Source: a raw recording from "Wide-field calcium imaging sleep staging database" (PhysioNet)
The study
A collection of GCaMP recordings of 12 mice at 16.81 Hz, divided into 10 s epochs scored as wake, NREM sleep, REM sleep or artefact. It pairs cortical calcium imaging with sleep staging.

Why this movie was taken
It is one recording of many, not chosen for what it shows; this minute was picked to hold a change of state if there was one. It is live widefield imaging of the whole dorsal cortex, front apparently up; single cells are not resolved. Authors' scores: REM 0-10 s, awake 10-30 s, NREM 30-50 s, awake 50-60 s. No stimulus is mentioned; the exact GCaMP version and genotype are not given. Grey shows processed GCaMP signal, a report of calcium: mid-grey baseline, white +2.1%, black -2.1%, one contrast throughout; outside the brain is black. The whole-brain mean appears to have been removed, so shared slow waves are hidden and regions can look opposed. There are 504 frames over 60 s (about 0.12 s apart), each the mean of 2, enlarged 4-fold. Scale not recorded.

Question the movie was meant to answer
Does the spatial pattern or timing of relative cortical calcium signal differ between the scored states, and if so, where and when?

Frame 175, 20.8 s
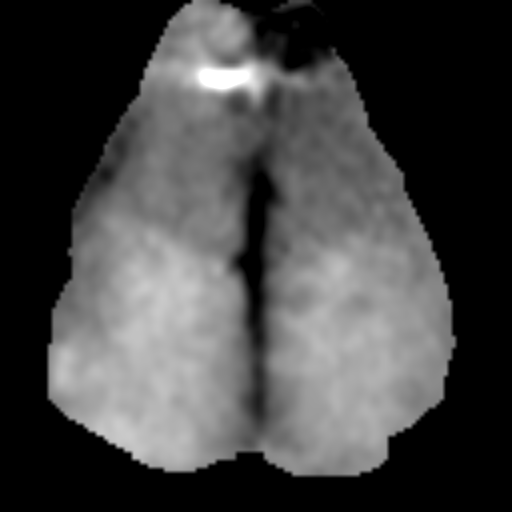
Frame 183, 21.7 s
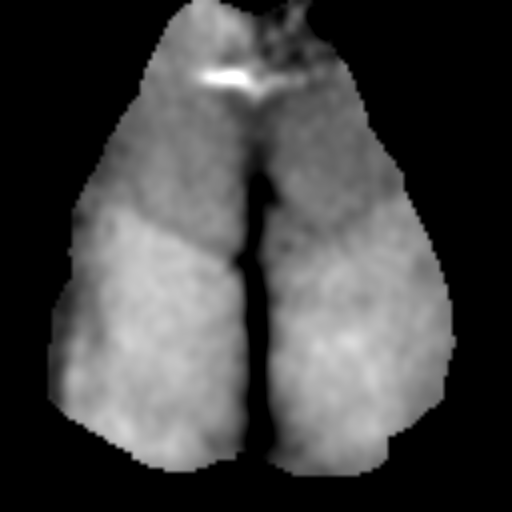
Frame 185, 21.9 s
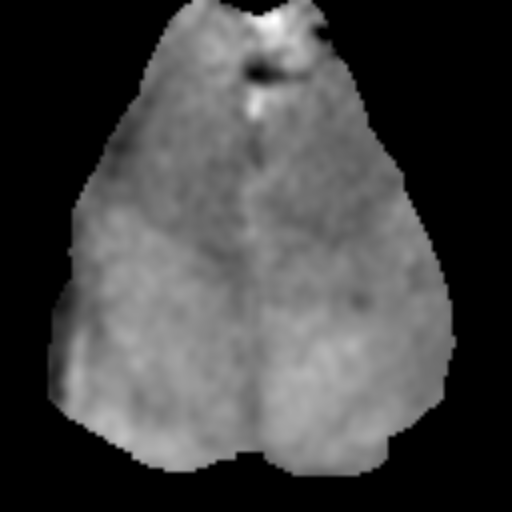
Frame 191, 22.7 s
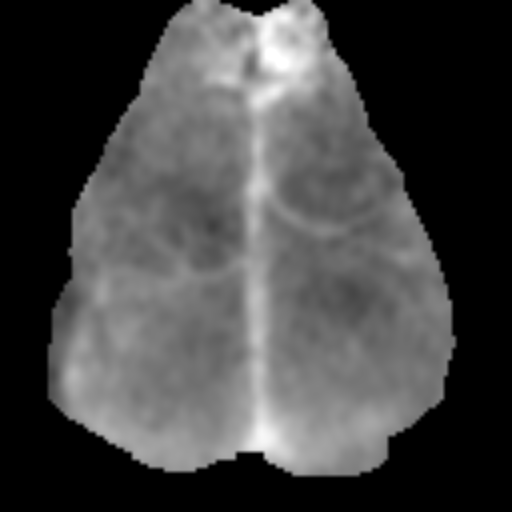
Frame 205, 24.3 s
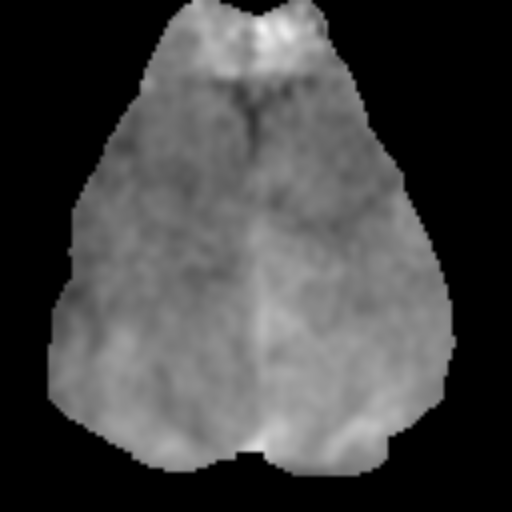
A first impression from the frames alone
Structures with little GCaMP may expose the removed global calcium signal, with one opposed pattern linking the wake burst and the later dips. Seen: at 20.8-21.7 s parietal cortex is high while the sinus, one olfactory bulb and parts of the lateral margin are black or dark. During many dips (25.6, 28.6, 33.4, 42.7 s) the arrangement reverses, with central parietal cortex low and the sinus, bulb and visual margins bright. Established: subtracting a brain-wide mean forces weakly responding tissue to show the inverse of the shared signal. Inference: much of the map could be one hidden global calcium change scaled by local GCaMP content, depth or optical access, so the 'regional' dip may be a cortex-wide fall that is largest in the centre. Limits: the sinus stayed bright at 50.1 s with little dip, its front and back sometimes had opposite signs, and the event at 21.9 s ended faster than GCaMP usually decays.

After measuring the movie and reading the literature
Midline vein mirrors cortex; sleep dip mostly unexplained
In one mouse the big midline vein brightens when the central cortex briefly darkens, probably in large part because the brain-wide average was removed, but this accounts for at most about a third of the longer darkening of the central cortex during sleep.

First, what could not be tested: the raw global mean, haemoglobin, GFP, movement and resting brightness are absent, so every statement about cause is inference. All values are relative signals with the mean removed, averaged over 2 raw frames, clipped, from one chosen minute.

The first reader proposed that tissue with little GCaMP shows, upside down, the brain-wide calcium signal that was removed, and that one such pattern links the wake burst to later dips.

For brief changes this is partly right in this mouse. In 25 of 28 brief parietal dips and rises outside the burst, the sinus moved the opposite way; r = -0.70. The event-free sinus map matches the inverted burst (r = -0.83; by epoch -0.51 to -0.82), and its slope predicts a parietal rise of 1.11% against 1.00% seen. So the burst is of a kind with the brief changes, against what I first concluded. But subtracting a mean could have produced much of this: shifting low-signal tissue in time and re-subtracting gives r = -0.41 on average, -0.56 at most. Of four other mice, one (Ms4) is barely beyond its null, two within it and one opposite; the same mouse's second movie agrees. Left bulb and rostral sinus follow poorly.

The link to the sustained sleep dips fails. The four named dips resemble each other (0.74-0.93) but only weakly invert the burst (-0.07 to -0.49). Visual margins are bright in the burst and in the dips. From the early epoch to NREM, parietal cortex falls 0.70%; the sinus predicts 0.06, the right bulb 0.23, both 0.16. Evidence the other way: the right bulb is brighter in all four dips, and slow gain could differ from fast. So most of the dip is a separate relative regional pattern; whether calcium, blood or partly subtraction is untested.

The burst may also contain a mechanical, optical or venous step. The sinus switches within single frames (+1.64 against 0.50 elsewhere), though right parietal and visual cortex do not switch unusually fast, and abrupt steps occur in other movies. A sharp V-shaped border (step 0.65%, against 0.07-0.10% nearby) is about twice as steep relative to parietal signal as at other times, but is present then too. Its nature is unknown.

Nearest opened paper: PMC5648115, which regresses the global signal per pixel and reports opposed regions under anaesthesia. If done so here, the reader's premise weakens. The dataset's own paper was not found. Overall, a caution about processing, not a biological finding.

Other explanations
A. One hidden global calcium change explains event, brief changes AND sustained dips (the reader's full claim): about 15%. For: slope and map match for event and brief changes; right bulb bright in 4 of 4 dips. Against: dip maps barely invert the event; at most about a third of the NREM dip predicted; left margin moves the wrong way. B. Subtraction arithmetic alone from venous/bulb change: about 15% for brief changes, since leak gives -0.41 to -0.56 against -0.70/-0.71; about 5% for the event, because a uniform offset cannot give posterior +0.82 with frontal -0.07. C. Vascular signal without calcium for brief changes: about 25%; sinus and bridging veins move together; no test here. D. Sideways brain shift: about 5%; the sinus is one-signed in cross-section; other axes untested. E. If the authors regressed the global signal per pixel, as in PMC5648115, average gain differences would already be removed; unknown here. Rivals B, C and E are not exclusive of (1).

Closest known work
Nearest: PMC5648115 (opened in passages): GCaMP mouse cortex, global signal regressed from each pixel, front-back anticorrelation at 0.4-4 Hz under anaesthesia tied partly to propagation delay; it cites global-signal anticorrelation work. Same: opposed regions after global removal. Differs: anaesthesia, no sinus or bulb, no state-change dip. PMC11931294 (opened in passages): early haemoglobin fall in draining and meningeal veins at locomotion; reflectance, and such a fall would brighten rather than darken fluorescence, so it does not explain the dark sinus. PMC8802326 (opened in passages): locomotion raises intracranial pressure. PMC12119086: search result only, not opened. Left as new: only the descriptive detail in this mouse.

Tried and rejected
Sinus 0.5-4 Hz power as a slow-wave readout: NREM 0.0030, 0.0015; REM 0.0014; wake 0.0048, 0.0045: no support. My earlier reading that the border is unique to the event: withdrawn. My earlier reading that the event is unrelated to ordinary brief changes: withdrawn. After removing parietal, sinus-bulb r falls 0.57 to 0.25 and sinus-margin 0.54 to 0.24, but others become negative (sinus-left bulb -0.30, margin-rostral sinus -0.45), and a vascular signal would behave likewise, so not decisive. Clipped-depth estimate: 0.12-0.94% depending on mask, rough only. Border as coronal suture: untested.

